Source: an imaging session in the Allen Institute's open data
# The lull after a grating: what 227 synaptic sites deliver to dendrites in mouse visual cortex

For the dendrites in this session, the end of a picture was an event in its own right. A full-screen grating raised their average excitatory input modestly. About 170 ms after it vanished, most of their synapses grew quieter together, well below the level they kept up in front of a plain grey screen. This lull was about as deep as the preceding response was high, though briefer. It also depended on recent history: it grew shallower when one grating was repeated, and it usually deepened after a rare one.

Beneath that slow, shared rise and fall, the individual synapses were selective and only weakly correlated. Twenty of them could usually tell which of fifteen gratings was on the screen.

## The system and the experiment

A cortical neuron collects thousands of excitatory synapses, each releasing glutamate when its own axon fires. A fluorescent glutamate sensor on the dendrite makes those releases visible one site at a time. It shows what a neuron is told, and leaves out both inhibition and the neuron's own spikes. Earlier work with such sensors found sharply tuned signals confined to single spines (Nature Methods, 2025, doi:10.1038/s41592-025-02965-z).

Here a fast two-photon microscope, SLAP2, followed 227 sites on dendrites in two planes, 91 in one and 136 in the other. The mouse was an eight-month-old male, injected over the left visual cortex. The records name neither the sensor nor the cell type or depth. I read the signals as glutamate because they were spine-sized and lasted only about 40 ms. The branches may well belong to one pyramidal neuron, but that is unproven. Close neighbours share light, so the 227 sites amount to 142 well-separated ones.

For 66 minutes the mouse watched a screen, with no recorded task, and it ran on a wheel during 46% of the trials. Drifting gratings appeared for 367 ms, once every 700 ms. Three mixed blocks showed fifteen directions and a blank in random order. Between them came two repetitive blocks, in which one direction, first 0° and later 90°, filled 94% of the trials. The remaining trials were rare directions or omissions. Small patches mapped receptive fields at the end.

Times are measured from the change of light on the screen. The mean input in both planes reached half its initial rise at about 65 ms. Sizes are in points, one point being a fluorescence change of 1% of baseline (ΔF/F), and ± gives a standard error. "Mean input" is the average over sites. Every measurement comes from this one session.

## Most synapses grow quieter after the grating

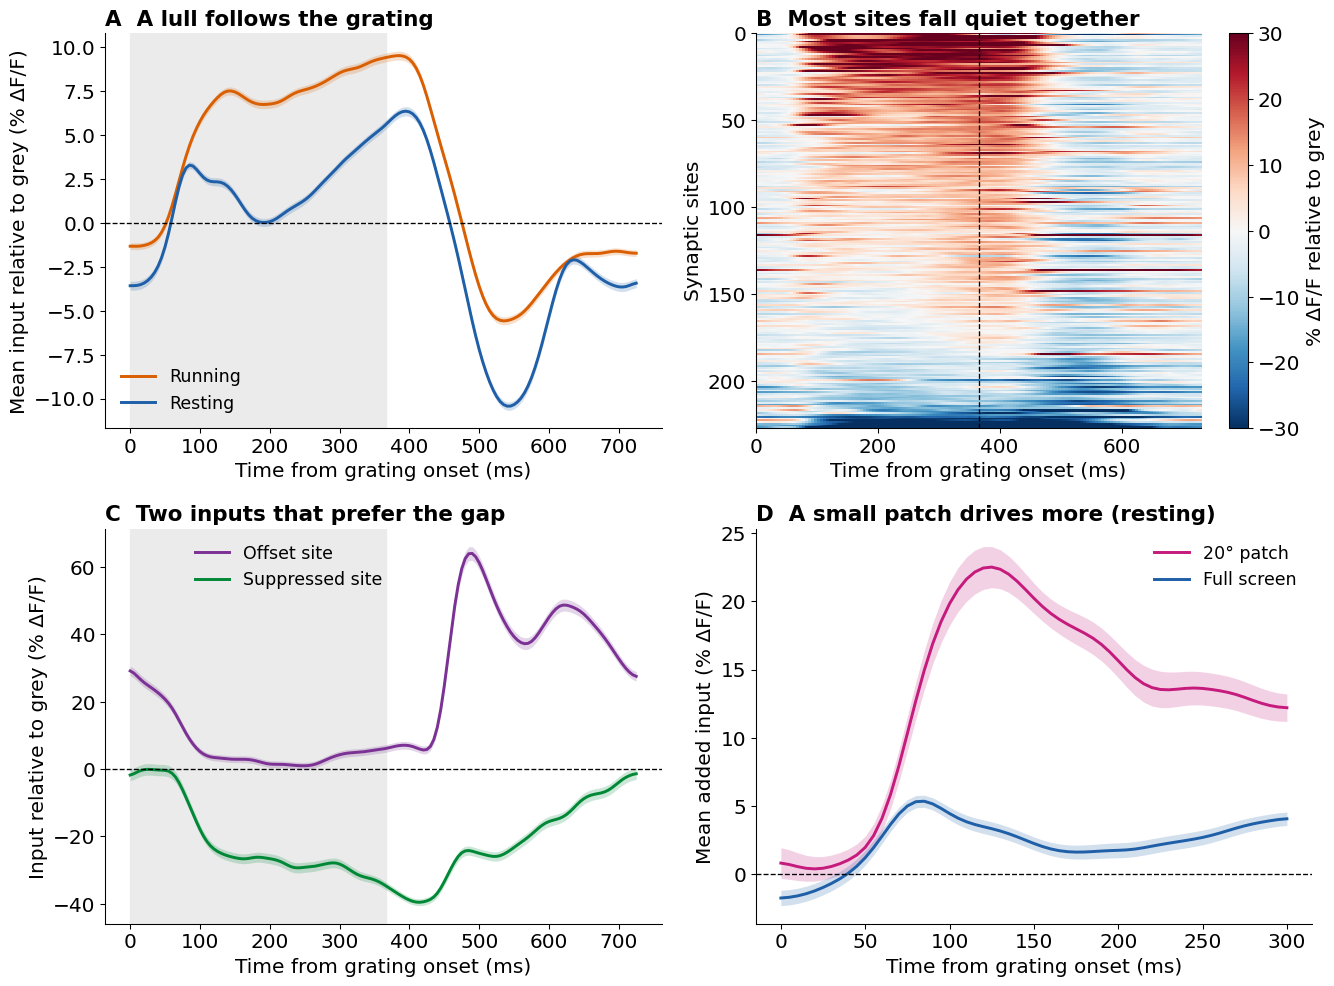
In the mixed blocks, gratings lifted the mean input 4.9 ± 0.4 points above its level on blank trials. Between 500 and 600 ms after onset, it lay 7.0 ± 0.4 points below that level (panel A; shading marks the grating). The lull was deepest about 170 ms after the grating ended, and stayed beyond half depth for about 100 ms. Summed over time, it took back about 60% of what the grating had added, and at rest all of it or more. It involved 158 of the 227 sites, in both planes (panel B), and the same 70% of the well-separated ones. Large release events thinned by a third. The average site produced 0.36 per second on grey, 0.55 during gratings and 0.24 in the lull.

Tired synapses would be the simplest explanation, but the lull did not depend on a site having worked. Sites dropped by 5.7 points after gratings that had not driven them, and by 4.2 points after gratings that had driven them hard. Stray screen light cannot account for it, since the screen showed the same grey in the lull as in a blank. Nor is body movement a likely cause, because the lull was about 10 points deep when the wheel stood entirely still.

Much of the presynaptic population therefore probably slows its firing together. Inhibition that outlasts the visual drive would do this, and so would a brief drop in thalamic firing. Other work has found that visual stimuli can set off 3–5 Hz oscillations that make mouse cortical neurons less responsive (Einstein and colleagues, 2017). My guess is that the lull resembles one downswing of such a rhythm. The session itself shows a dip and a partial rebound, and the next grating arrives too soon to tell more.

## A minority of inputs prefer the gap

Averaged over directions, gratings excited 141 sites. Two smaller groups carried a different message (panel C). Twenty-four sites, 11% of the total, released less during gratings than on grey, by 13 points on average. Twelve sites, at nine separate spots, released more after the grating than during it or on grey, just as the majority quietened. The clearest of these offset sites responded to the end of every direction, and was still active when the next grating began. Thirteen more sites stayed above the grey level in the gap, but most were only trailing off from their response to the grating.

These dendrites are thus told separately that a pattern is present, that the screen is empty, and that a pattern has just gone. The suppressed sites could be fed by neurons that contrast inhibits. The offset sites could be fed by neurons that rebound from inhibition, or that respond to the change back to grey. The recording does not reveal where either kind of axon comes from.

## A small patch delivers more than the whole screen

Receptive fields could be mapped for 165 sites. Of these, 82% peaked within about 20° of one spot, which lay at the edge of the mapped region. In the resting mouse, a 20° patch on that spot added about 16 points to the mean input over 60–300 ms (panel D; 36 presentations). Full-screen gratings in the same three directions added only 3 points, and the best full-screen direction added about 8. The patch was the stronger stimulus at 172 of the 227 sites.

Large stimuli are known to suppress most neurons in mouse primary visual cortex (Ayaz and colleagues, 2013). Some of that suppression may already be present in the excitation a dendrite receives, presumably because the neurons supplying it are suppressed themselves. That would explain why the full-screen response was so modest. Size was not the only difference, however. The patches had finer, faster stripes of slightly lower contrast, and they came last in the session. They also hopped about without pause, landing near that spot only every few seconds. The fivefold gap is therefore not a clean measure of surround suppression.

## Running halves the lull and sustains the response

Running changed the balance between the two halves of the response (panel A). At rest, gratings added 2.8 points and the lull removed 9.1. During running, gratings added 7.2 points and the lull removed 4.9. The resting response also sagged back to the grey level at about 200 ms, whereas the running response held. The mouse ran more in the middle of the session, but slow drift does not explain the difference. Within the first block alone, running doubled the response, from 4.1 to 8.5 points, and nearly halved the lull.

Sites largely kept their preferences, with a median correlation of 0.82 between their running and resting tuning curves. Their responses to effective directions grew by about 40%, and offset responses doubled. Running is known to weaken surround suppression (Ayaz and colleagues, 2013), so one loosening of inhibition could plausibly both raise the response and shrink the lull. Without a pupil record, running cannot be separated from arousal.

The inputs gave little warning that the mouse was about to move. Across 111 starts, the mean input rose by only 1–1.5 points in the last quarter second of stillness, and no single site changed reliably over the last half second. It had risen by about 8 points 250–500 ms after the wheel began to turn, though tissue movement may contribute to that jump. These synapses mostly accompany running and hardly anticipate it.

## Repetition softens the lull, and rare gratings usually deepen it

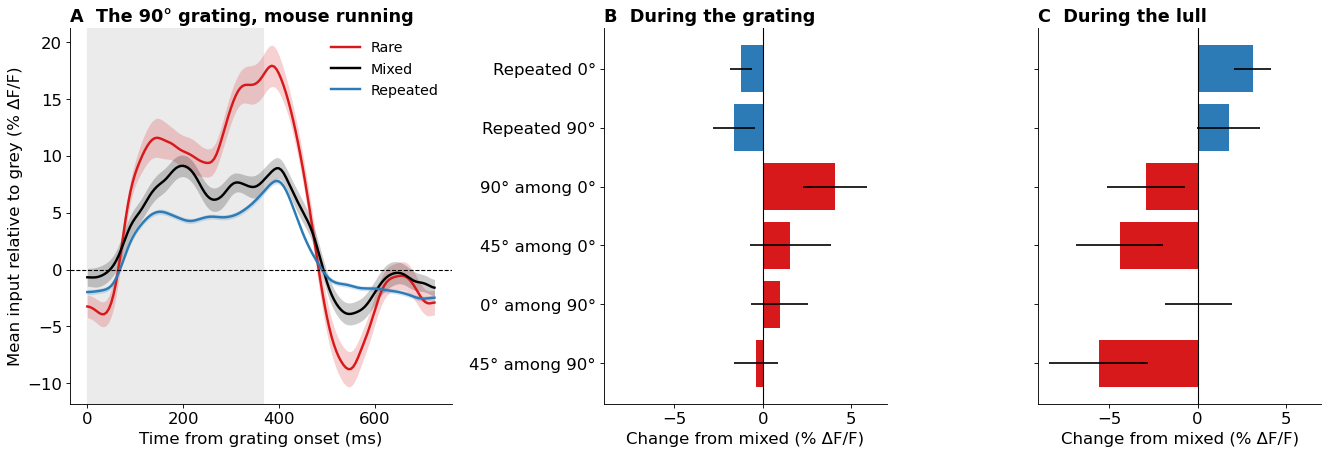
Panel A shows one grating in its three roles. Panels B and C compare each repeated or rare grating with the same direction in the mixed blocks, allowing for running and time in the session. Their error bars are 95% intervals.

Repetition weakened the inputs that carried the repeated grating. Sites driven by 0° lost 40% of their response when it was repeated, and sites driven by 90° lost 42%. Sites indifferent to those gratings changed by less than one point. The adaptation was thus specific to the active pathway. It could arise from depleted release, from reduced firing upstream, or from both.

Neurons in mouse visual cortex can respond more to a rare stimulus than to the same stimulus in a varied sequence, an effect called deviance detection (reviewed by Ross and Hamm, 2020). While the grating was on, that effect was clear in only one of four cases here. A 90° grating among 0° gratings drew 4.1 ± 0.9 extra points, with the largest excess late in the response. The reverse case, 0° among 90°, drew 1.0 ± 0.8, and neither rare 45° grating was reliably enhanced.

The lull followed context more often. It was 2.4 ± 0.4 points shallower after repeated gratings, a difference that was gone soon after 600 ms, and 2.9 ± 0.6 points deeper after rare ones. The deepening appeared in three of the four cases and in both planes, and it held for responses of equal size. The 45° grating among 90° gratings drew an ordinary response, yet its lull was 5.6 points deeper. The exception was 0° among 90°, which showed no change. Each case rests on only 18 to 27 presentations. The two 45° cases also share comparison trials with an unusually shallow lull; against all mixed directions, they were 2–3.5 points deeper.

Two things changed in the lull. The twelve offset sites released about 14 points more after repeated gratings and 14 points less after rare ones. The other sites shifted the same way by about 2 points each. One guess covers both effects. A fresh stimulus recruits strong, lingering inhibition, and repetition wears down the pathway that recruits it. This would need only adaptation, with no expectation on the circuit's part.

When the repeated grating failed to appear, the dendrites received no replica of it. The sites that normally carried it sat 3–6 points lower than on blanks in the mixed blocks, and the mean input over the whole empty trial changed by less than one point. A few inputs did mark the omission. Seven sites released more than on those blanks when 0° was missing, and five others when 90° was missing, while about as many released less. The clearest, a site that gratings normally suppressed, climbed through the grey and averaged about 80 points extra, but only when 90° was missing. Such selectivity suggests an after-effect of the repeated grating, though a specific expectation cannot be excluded.

## Synapses take turns, and a few dozen identify the grating

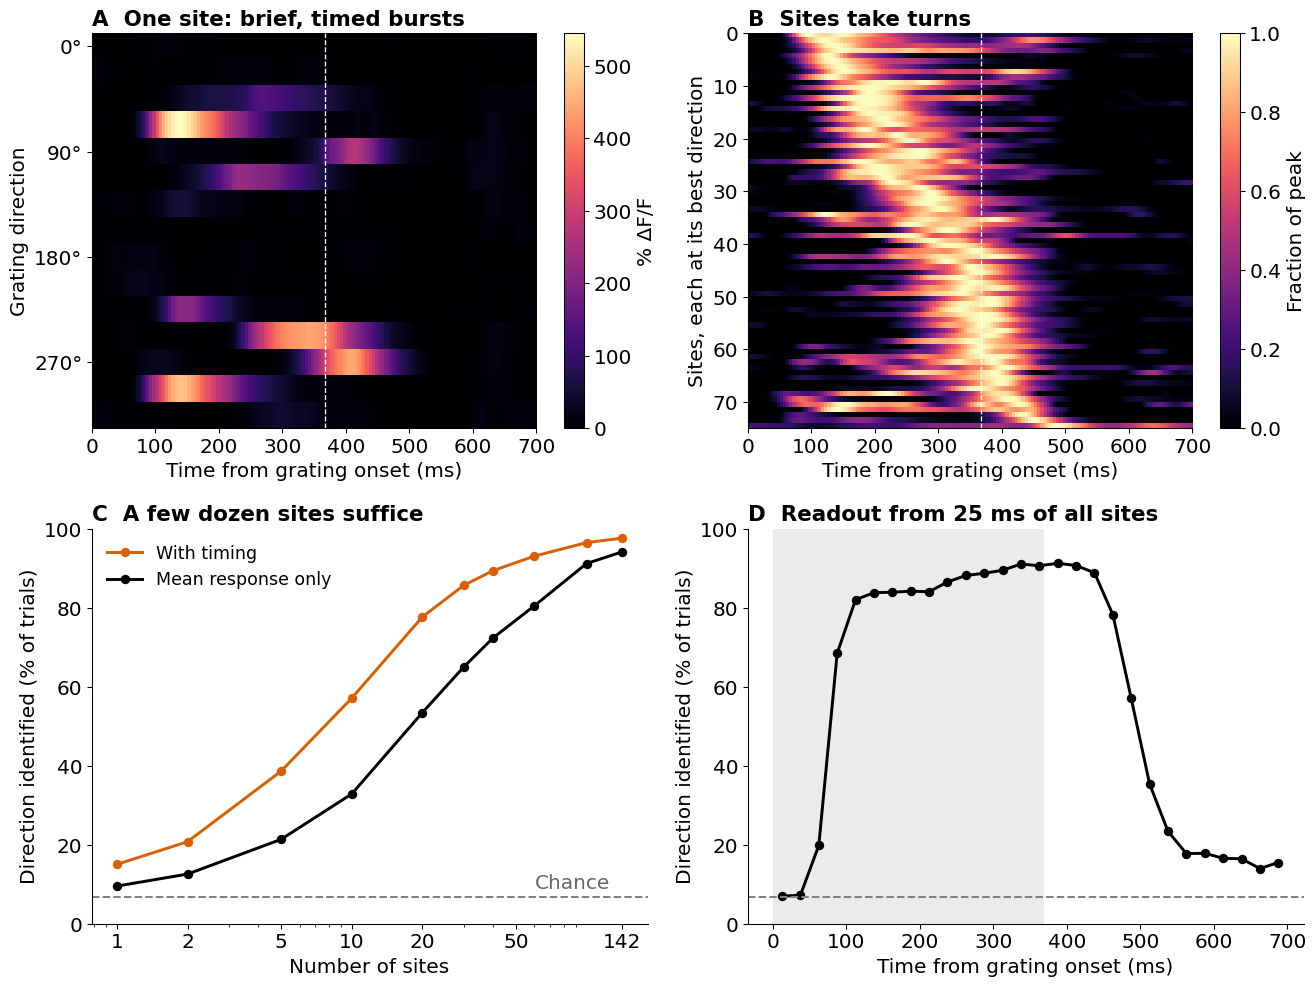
Every site distinguished among directions to some degree, while none did when the direction labels were shuffled. Some of that selectivity may be borrowed from bright neighbours. Among 75 strong, well-separated sites, the typical one exceeded half its best response for just three of the fifteen directions. Preferences covered all orientations but leaned towards one near 115°. About half of the well-separated sites preferred an orientation within 30° of it, where an even spread would give a third.

Most strong sites released in a burst, at a time that depended on the direction (panel A; the dashed line marks the grating's end). Bursts lasted a median of 165 ms in the trial average. Most peaks fell between about 140 and 400 ms, and typically repeated to within 15–20 ms in separate sets of trials (panel B). The set of active synapses therefore turned over while the grating drifted. Trial-averaged patterns 250 ms apart correlated at only 0.20, against 0.95 for the same moment in another set of trials. Single trials were much noisier, matching one another at about 0.3.

Those 250 ms are half a cycle of the grating, the time a dark stripe takes to replace a bright one. The likely sources are neurons like simple cells, each firing when a stripe crosses its own receptive field. Pooling them gives the dendrites a fairly smooth total made of constantly changing parts.

Those parts were very informative. On held-out single trials, 20 randomly chosen sites identified the direction 78% of the time when their timing was used, and 53% without it (panel C). Chance is 7%. Forty sites reached 89% and all sites 98%, whereas the mean input alone managed 17%. A single slice of activity 75–100 ms after onset already gave 68% (panel D). A readout learned in the first block was still 89% correct in the last, some 45 minutes later. The gain from timing depends on each grating replaying the same sequence of stripes.

Behaviour was much harder to read. Twenty sites told running from rest on 66% of trials, and 142 sites on 83%, in a choice between only two states.

## Pairs of inputs are weakly linked, apart from a few distant twins

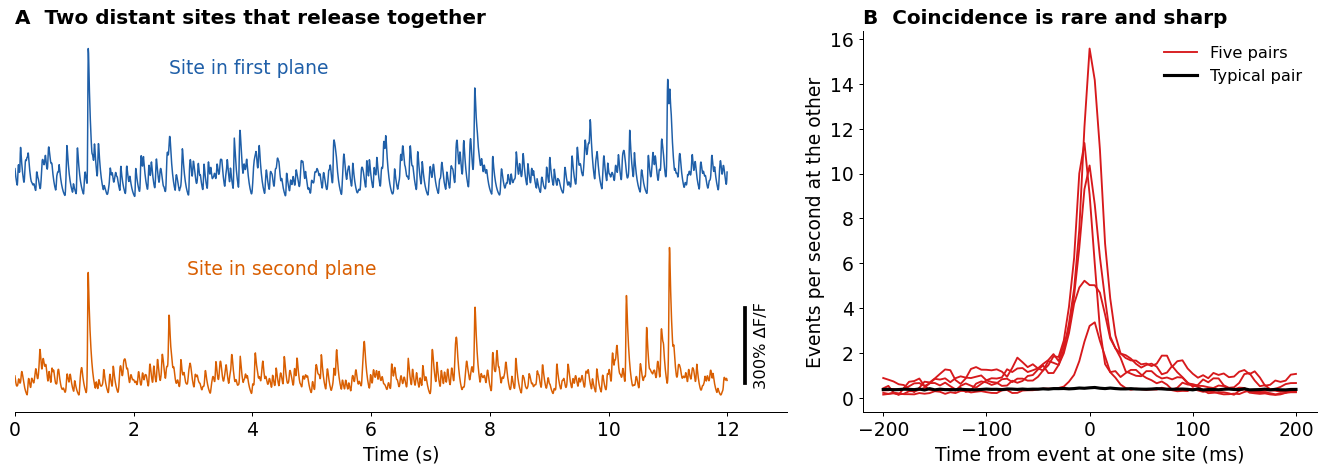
Once the stimulus-locked response was set aside, two sites in different planes correlated on average at only 0.01 from moment to moment, and 0.03 from trial to trial. Measurement noise lowers both figures, and the small shared part adds up. The two planes' mean inputs rose and fell together across trials with a correlation of 0.65, even at rest, perhaps following the state of the cortex.

On blank trials, distant sites correlated at 0.017. That activity bore only a faint trace of the visual responses: similarly responding pairs correlated at 0.029 and oppositely responding pairs at 0.011. Each blank gave only about a second of grey, so longer spontaneous activity might look different.

The branches did not group similar inputs. Touching sites had similar tuning, with a correlation near 0.6, but the likeness was gone three to five site-widths away. Shared light or spreading glutamate is enough to explain so short a range.

Against this background, five of 24,667 distant pairs stood out (panels A and B). Their large events fell within 15 ms of each other 7 to 12 times more often than at slightly longer delays. For the median pair the figure was 1.1. Three of the five spanned the two planes. A sixth pair was too lopsided to trust, and weaker couplings were more common.

The coincidences persisted when the mouse was still, and the sites surrounding a partner did not share them, which argues against movement. They also did not look like one site seen twice. Each partner often released alone, and only 32–60% of one site's largest events were matched at the other.

The natural guess is that one axon makes both synapses, and that each releases with its own probability when a spike arrives. Against this, the partners' visual responses were only partly alike, with correlations from 0.34 to 0.84. A site that blends two axons could explain that, but so could two tightly synchronised neurons. Only anatomy could decide.

## What this adds up to

These dendrites receive two kinds of signal through the same synapses. Which sites release, and when, specifies the stimulus quickly and accurately. How much they release together depends on the kind of stimulus, on running and on what was shown before. In this mouse, part of the difference between a repeated grating and a rare one arrived after the grating had gone, as a withdrawal of excitation. Whether the receiving neuron turns that withdrawal into a change in its firing remains unmeasured.

